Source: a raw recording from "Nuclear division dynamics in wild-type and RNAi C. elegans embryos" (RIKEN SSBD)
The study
The collection holds 3D time-lapse recordings of early C. elegans embryos, either wild type or with one gene silenced by RNAi, made to measure nuclear division dynamics.

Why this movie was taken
It is one of several wild-type (N2) recordings in the collection; no gene is silenced and no treatment during filming is stated. It was not chosen for what it shows and may be uneventful. Imaging is label-free DIC, so there is no fluorescent marker and grey levels do not report any molecule. The six panels are six focal planes of the same embryo, 3.5 µm apart, in reading order (top row left to right, then bottom row), so a nucleus can pass from one panel to the next. Scale 0.158 µm per pixel. 180 frames, 40 s apart, from 0 to 119.3 min; time since fertilisation is not recorded. Anterior is not marked. Each frame was shrunk and divided by its median brightness, so changes in overall brightness cannot be measured. 19 frames are missing from this copy and appear black; these are gaps in the file, not events. Material between planes may be missed.

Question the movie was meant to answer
When and where do nuclei divide in an untreated early embryo, and how do they move between divisions?

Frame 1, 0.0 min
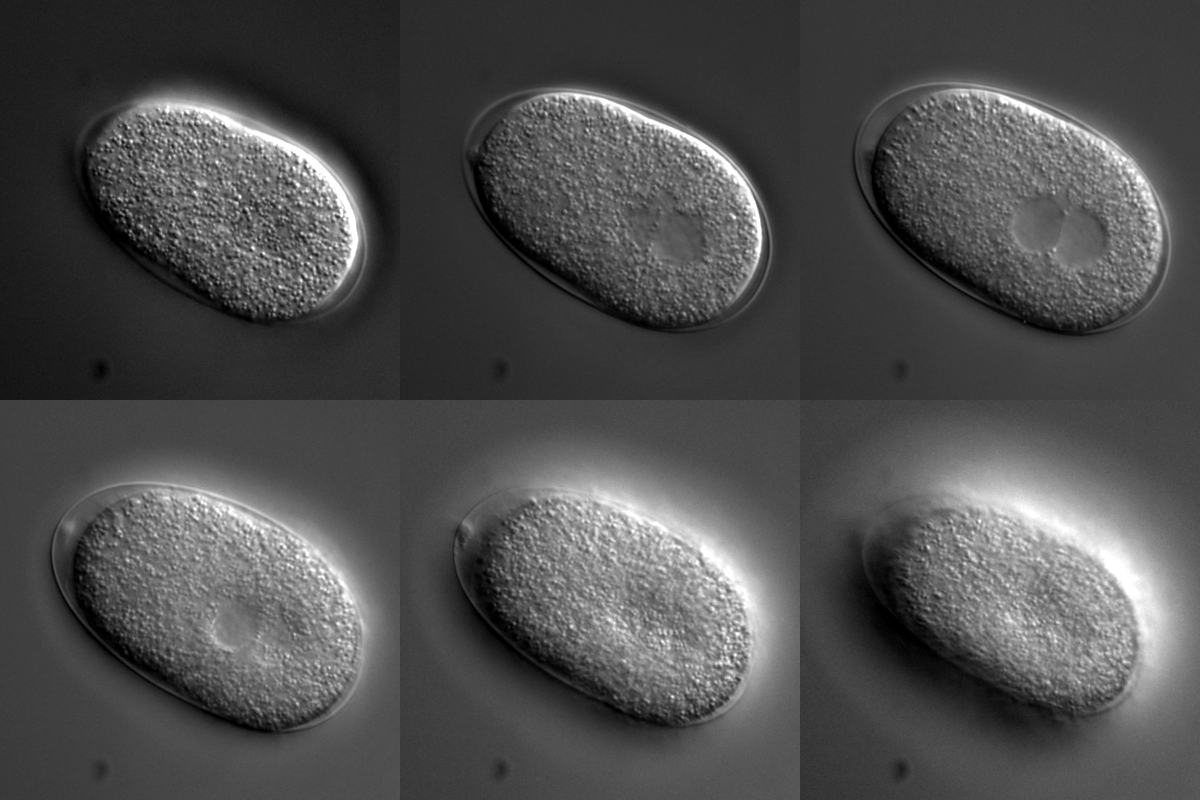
This is a one-cell C. elegans embryo, a fertilised egg inside its eggshell, and it is caught at pronuclear meeting. The egg and sperm pronuclei lie pressed together as two smooth discs, clearest in the third plane, with parts of them in the neighbouring planes. They stand out because their nucleoplasm excludes the yolk granules and other organelles that roughen the cytoplasm in DIC.

In other work, the sperm-derived centrosomes set the posterior pole, and their microtubules and dynein draw the maternal pronucleus toward the paternal one. The pair therefore meets in the posterior half, then moves to the centre and rotates so that the spindle forms along the long axis. Here the pair sits well off centre, so the nearer end is probably posterior. A small body in the gap between shell and cell at the opposite end may be a polar body, which would fit an anterior pole there. I cannot tell which pronucleus is maternal.

Both nuclear outlines are still intact, so the first mitosis has not reached envelope breakdown. With no gene silenced, the recording should give the normal timing, position and orientation of divisions, including the unequal first cleavage and the asynchrony between daughters that PAR polarity normally produces.

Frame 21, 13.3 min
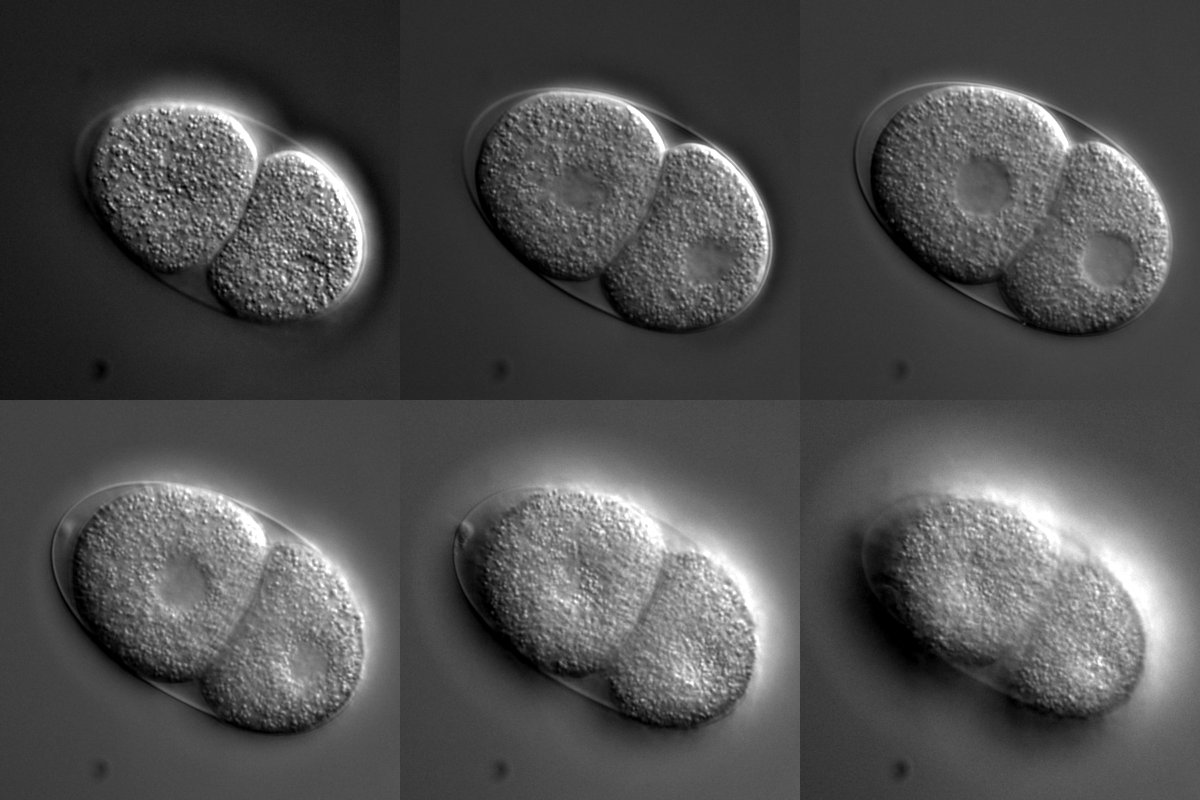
The zygote has completed its first mitosis and divided unequally into a larger AB cell and a smaller P1. P1 formed at the end where the pronuclei met, which supports calling that end posterior. By 2.0 min the pronuclei had moved to the middle of the egg and overlapped in depth, consistent with centration and rotation. By 4.7 min both nuclear outlines had gone, and a granule-poor streak along the long axis marked the spindle. Furrows were cutting in from both sides at 6.7 min, and a boundary separated the cells by 8.7 min.

In other work, PAR polarity enriches GPR-1/2 and LIN-5 at the posterior cortex, where dynein pulls harder on astral microtubules. The displaced spindle then places the actomyosin ring off centre; DIC does not show these forces.

Both daughters have since rebuilt round nuclei, which enlarged from 8.7 to 13.3 min, probably through nuclear import and chromatin decondensation. Both are in interphase or early prophase, and neither has entered the next division.

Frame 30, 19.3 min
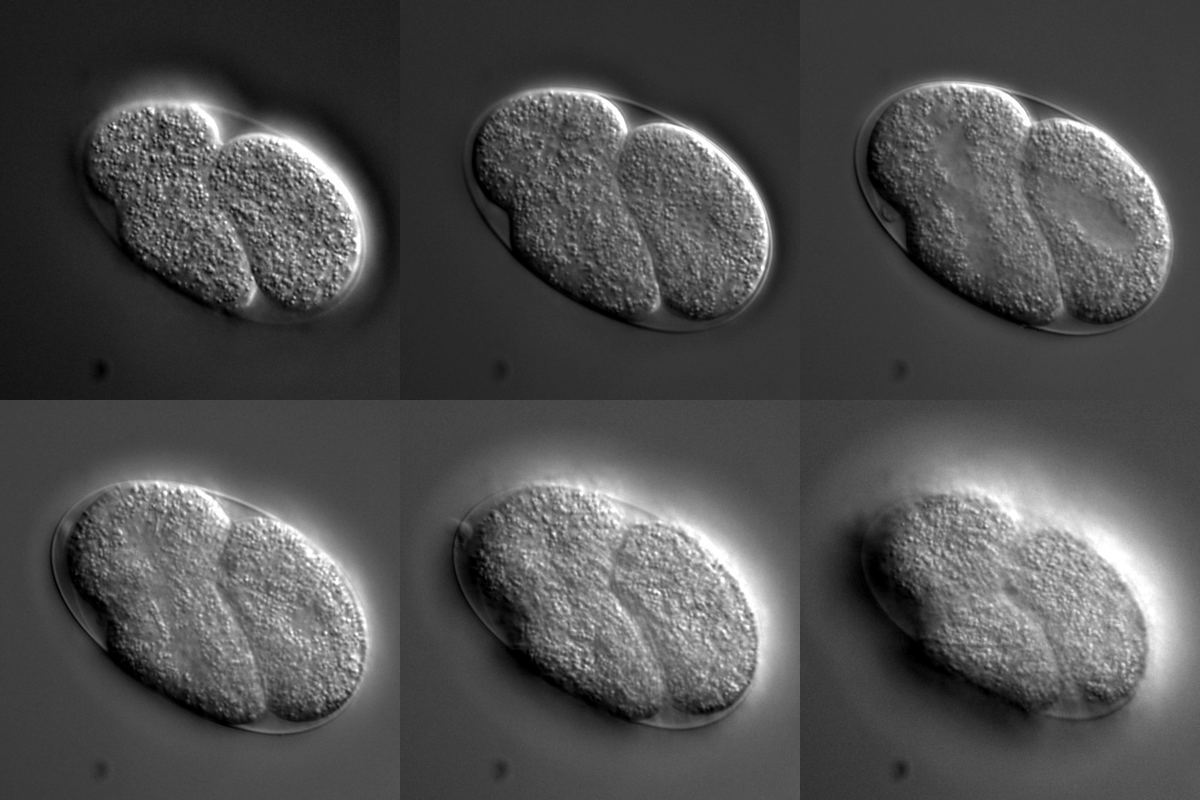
AB has entered mitosis ahead of P1 and is starting to divide. Both nuclei were still round and intact at 16.0 min. AB's nuclear outline was softening at 16.7 min and had gone by 18.0 min, so its envelope broke down in between, while P1 kept a round nucleus. By 18.7 min a granule-poor streak across the embryo marked AB's spindle.

By 19.3 min AB had stretched obliquely and a furrow indented its anterior side, although its cytoplasm was still continuous. One future daughter has slid back beside P1, displacing it sideways. Anaphase elongation in a tight shell could contribute, but in other work chiral counter-rotating cortical flow, rather than spindle elongation, drives the AB skew of about 37° (PMC7394549); DIC does not show that flow. That half is probably the future ABp, which would make its side dorsal.

P1's nucleus had earlier shifted toward AB, consistent with centration of its nucleus-centrosome complex. Its clear zone is now elongated along the long axis, suggesting spindle assembly. In other work, more PLK-1 and CDC-25 activity in AB and stronger replication-checkpoint activity in P1 set a lag of about two minutes (PMC7859328), and cortical pulling rotates P1's centrosomes; DIC shows only the lag and the axis.

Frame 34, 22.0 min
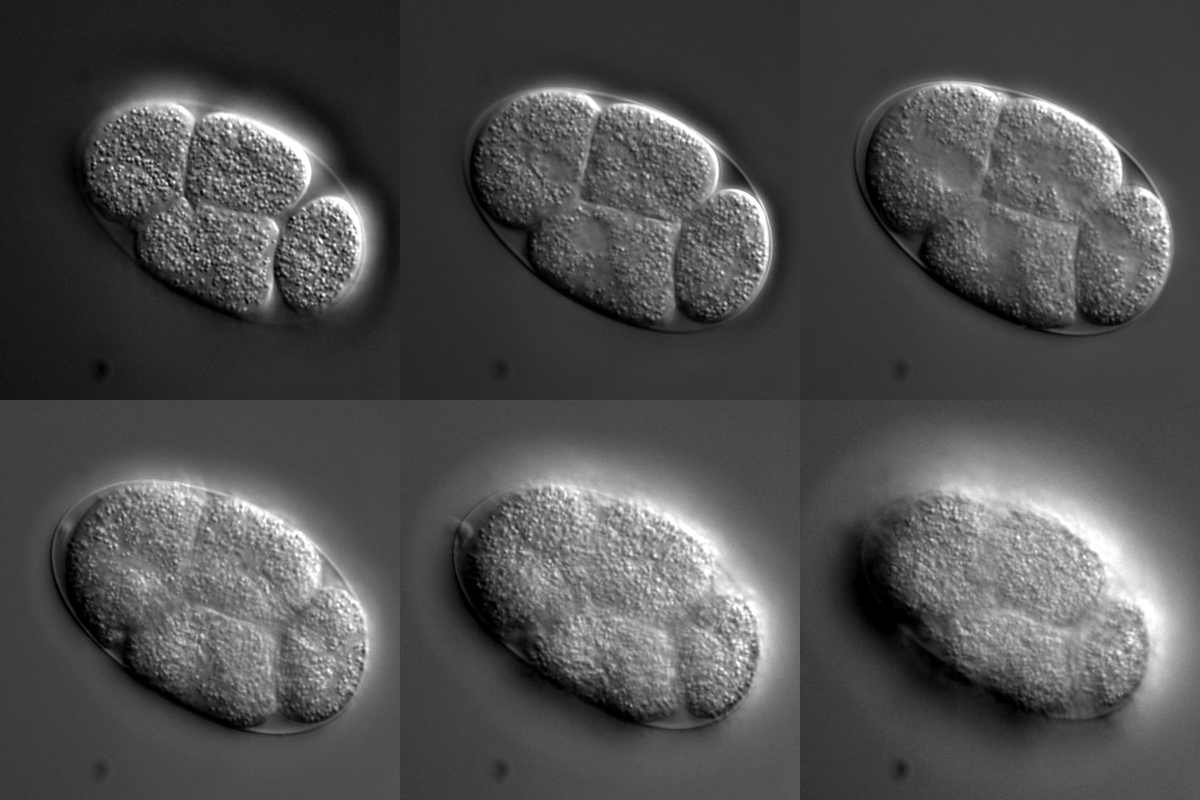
The embryo has reached the four-cell stage, with both AB and P1 finishing cytokinesis about two minutes apart. AB's furrow deepened by 20.0 min and largely separated its daughters by 20.7 min. P1 meanwhile stretched and bent around the posterior AB daughter, with a granule-poor streak along its length, consistent with anaphase spindle elongation. P1 was furrowing at 21.3 min and had split into a larger EMS and a smaller P2 by 22.0 min.

The cells now form the typical rhombus: ABa anterior, P2 posterior, and ABp facing EMS across the middle. This supports ABp's side as dorsal and makes EMS's side ventral. Shell confinement and cell contacts probably produce this packing. In other work, P2 signals to ABp through APX-1/GLP-1 and to EMS through Wnt; here P2 touches both but not ABa.

Clear, rounded areas in ABa and ABp near their shared boundary suggest nuclei re-forming, while EMS and P2 still lack crisp nuclear outlines.

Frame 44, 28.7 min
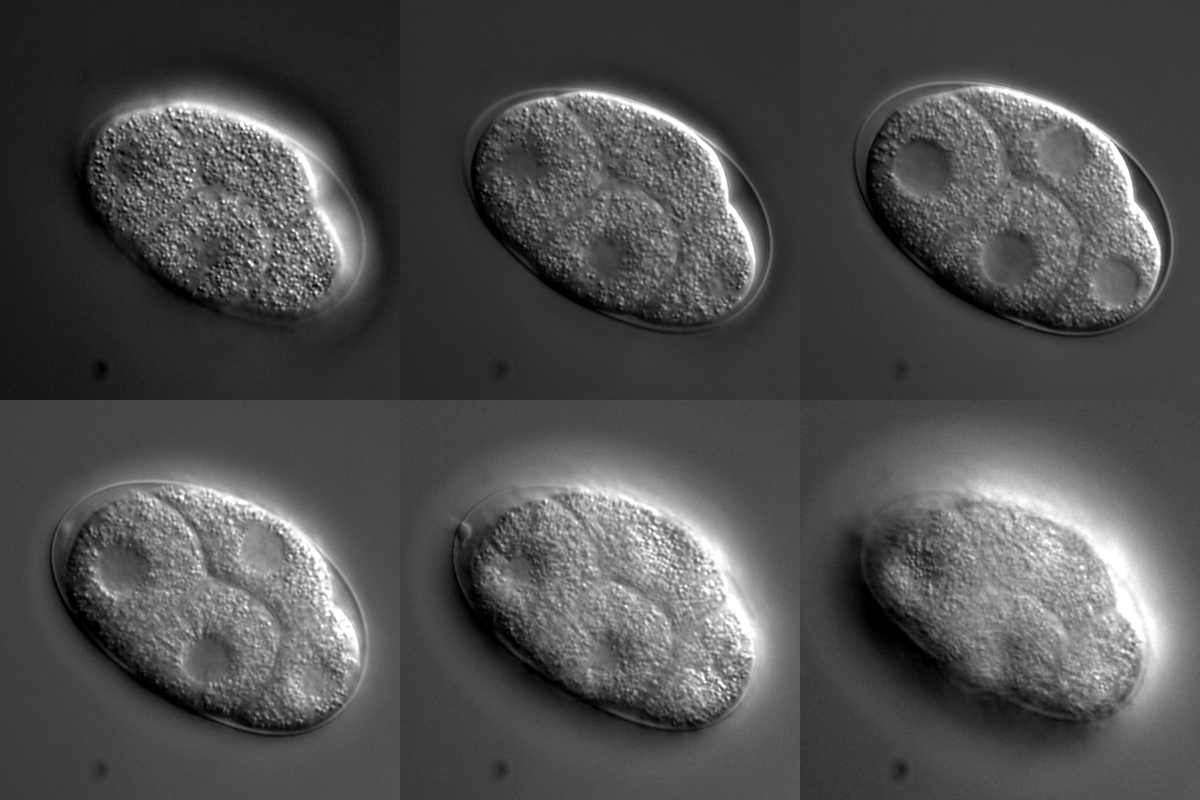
All four cells are now in interphase or early prophase, having rebuilt nuclei in birth order. ABa and ABp, which finished first, show clear nuclei by 24.0 min, while the EMS nucleus becomes distinct only around 25.3 min. The AB nuclei began near their shared boundary and have moved into the cell interiors, probably centred by microtubules and dynein. All four have grown, with the AB pair largest, consistent with nuclear import in larger, earlier-born cells.

Between 25.3 and 28.7 min the cells also changed shape. P2 lost its rounded post-division form and flattened against its neighbours, closing much of the cleft beside ABp. ABa and ABp then rounded together, bulging into EMS and P2, which now curve around them. This probably reflects rising AB cortical tension before mitosis, with softer EMS and P2 yielding; stronger adhesion could contribute, but DIC cannot separate them. Every nuclear outline is intact, so no envelope has broken down, but the paired rounding suggests that ABa and ABp will divide next.

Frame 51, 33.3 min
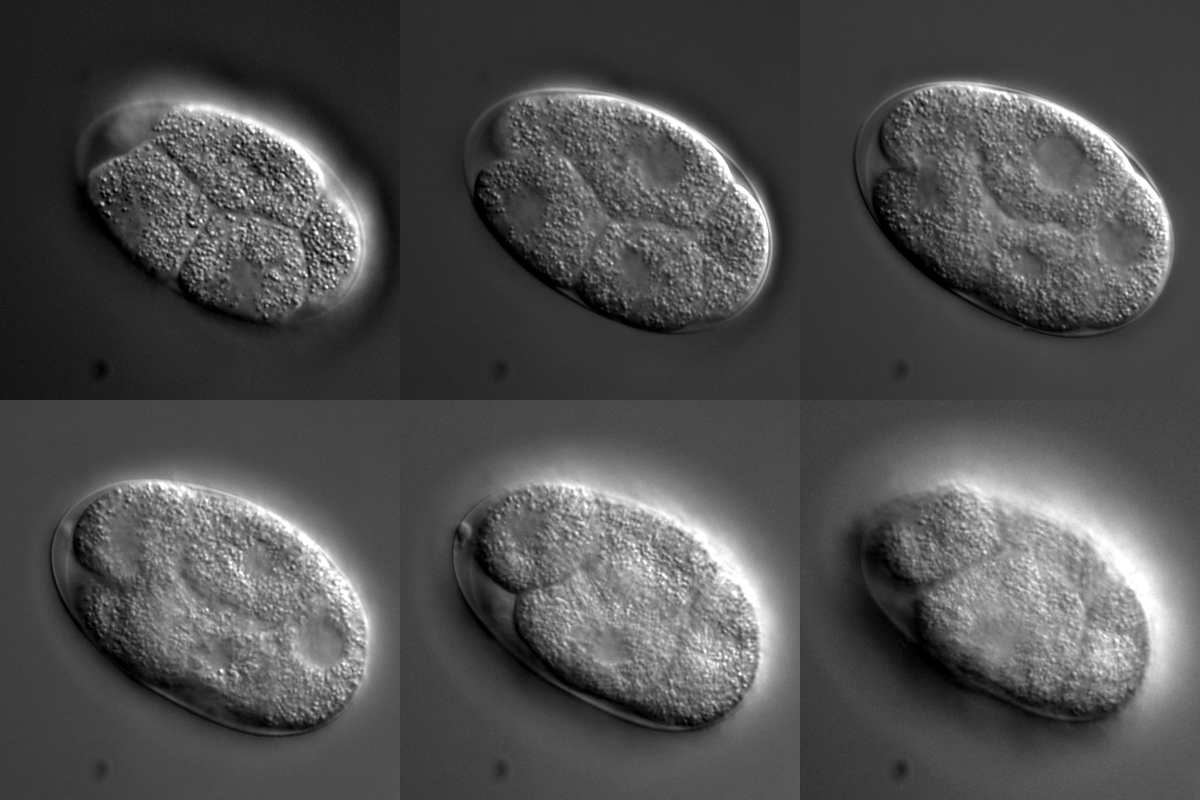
ABa and ABp have divided nearly in step, supporting the prediction from their paired rounding, while EMS and P2 remain in interphase or prophase with intact nuclei. AB nuclear outlines were blurring by 30.0 min and were replaced by irregular granule-poor patches by 32.0 min, consistent with envelope breakdown and spindle assembly. By 33.3 min each AB cell has daughters at opposite focal extremes, so both spindles elongated largely through depth, the left-right axis. Furrows facing along that axis are hard to see, so I cannot tell whether cytokinesis is complete.

The daughters are not stacked: in both pairs, the one in the last planes lies farther anterior. In other work, chiral cortical actomyosin flow skews these spindles and brings the left daughters forward. The last-plane cells are therefore probably ABal and ABpl, assuming normal handedness.

EMS now curves around the new cells, and P2 has shifted ventrally, closing their posterior cleft. Probably the elongating AB cells pushed them within the rigid shell.

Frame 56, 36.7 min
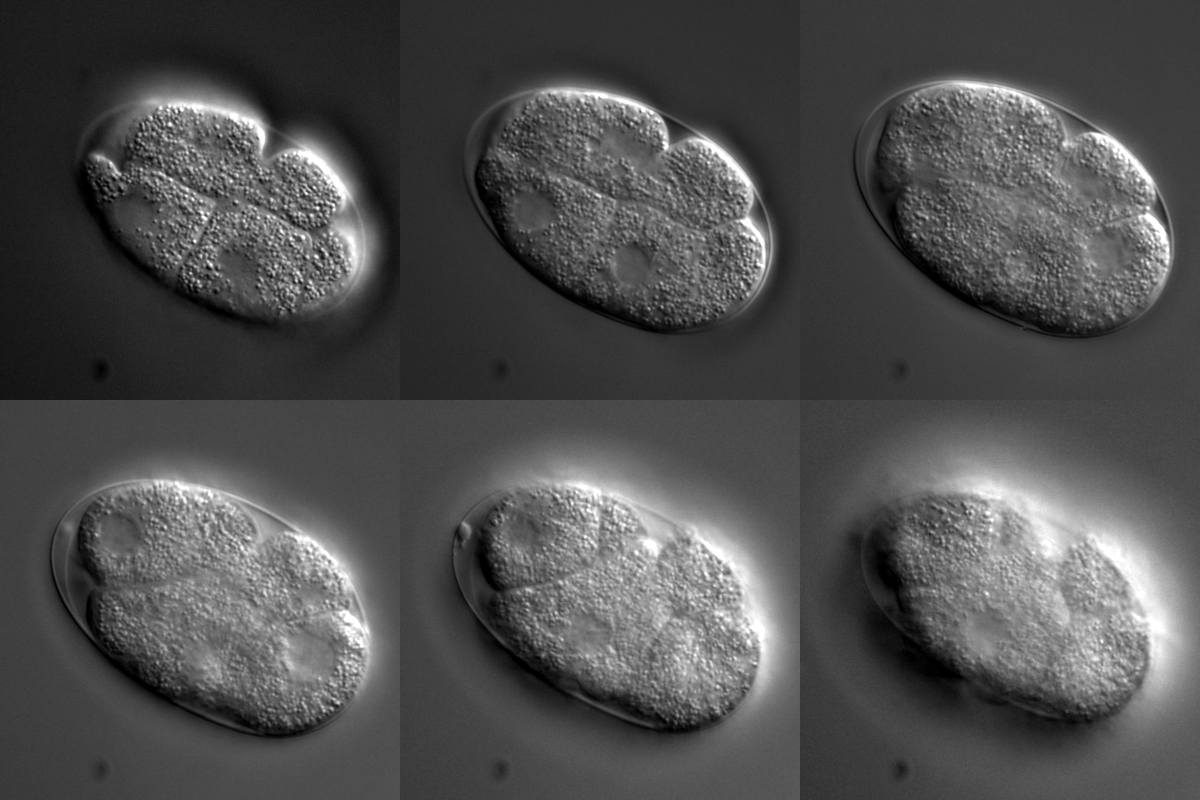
EMS has entered mitosis and is dividing into an anterior MS and a posterior E, while P2 lags with its nucleus intact. The EMS nuclear outline softened after 34.0 min and was lost by about 35.3 min, consistent with envelope breakdown. A ventral furrow appeared by 36.0 min and cut deeply by 36.7 min, but continuous cytoplasm beneath it in some planes leaves completion uncertain.

EMS cleaves along the anterior-posterior axis, with prospective E touching P2. In other work, P2's Wnt and MES-1/SRC-1 signals orient this spindle, and Wnt signalling lowers nuclear POP-1 in E to permit endoderm fate; DIC shows only the axis and contact. Prospective MS has extended forward over the anterior AB cells, probably pushed by spindle elongation within the shell.

The four AB daughters have rebuilt distinct, rounded nuclei at separate depths, so nuclear division is complete in both AB lineages. P2's delay continues the cell-cycle asynchrony of the posterior lineage.

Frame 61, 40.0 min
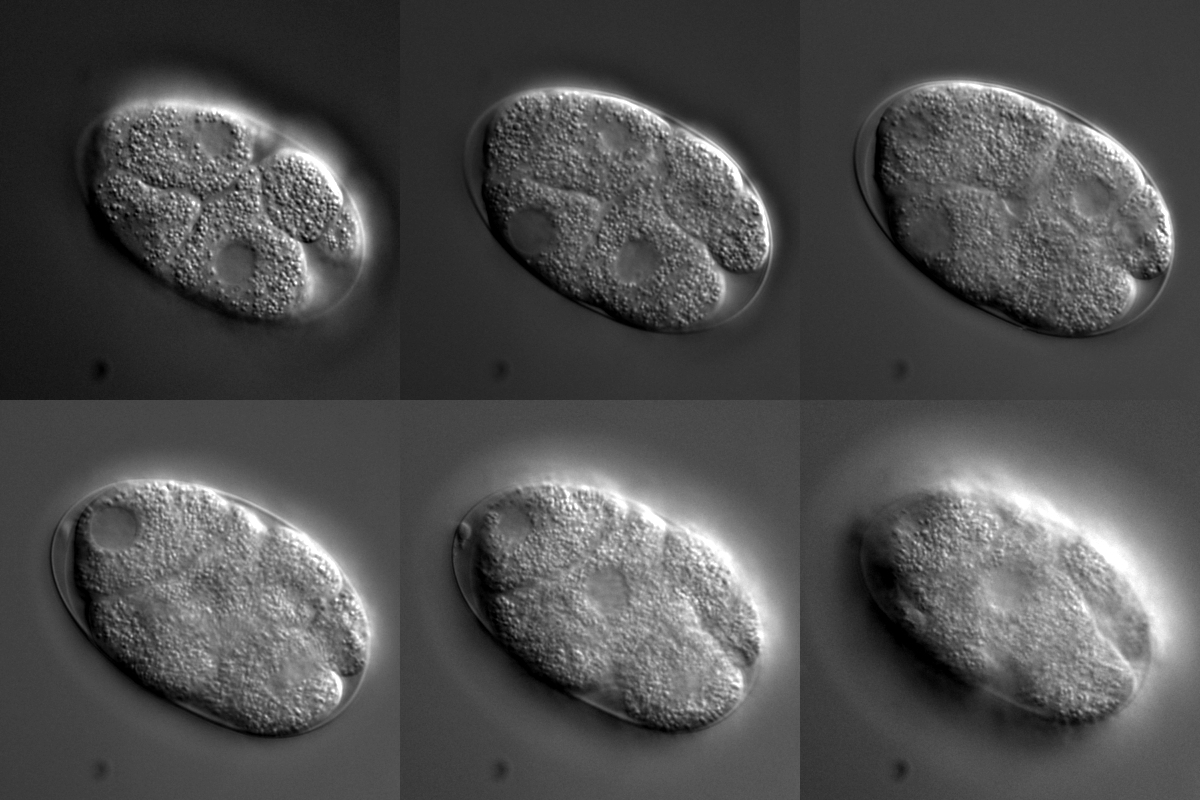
P2 is now dividing, about three minutes behind EMS, and is bringing the embryo to the eight-cell stage. Its nuclear outline faded after 37.3 min and a granule-poor zone replaced it by 38.7 min, consistent with envelope breakdown and spindle assembly. A furrow notched the posterior end at 39.3 min and cut deeply by 40.0 min, although completion is uncertain in depth.

The smaller-looking ventral product, touching E, is probably P3, and the dorsal one is C. In other work, P2 reverses its PAR polarity, partly through MES-1 signalling at the EMS contact, so P3 inherits the germline side next to the gut precursor; DIC shows only the arrangement.

MS and E have rebuilt distinct nuclei by 38.7 min, so EMS nuclear division is complete. The cells first rounded apart, then flattened together as their ventral cleft narrowed, probably as cortical tension relaxed and adhesion spread. All four AB granddaughters keep intact nuclei, so their next mitosis has not reached envelope breakdown.

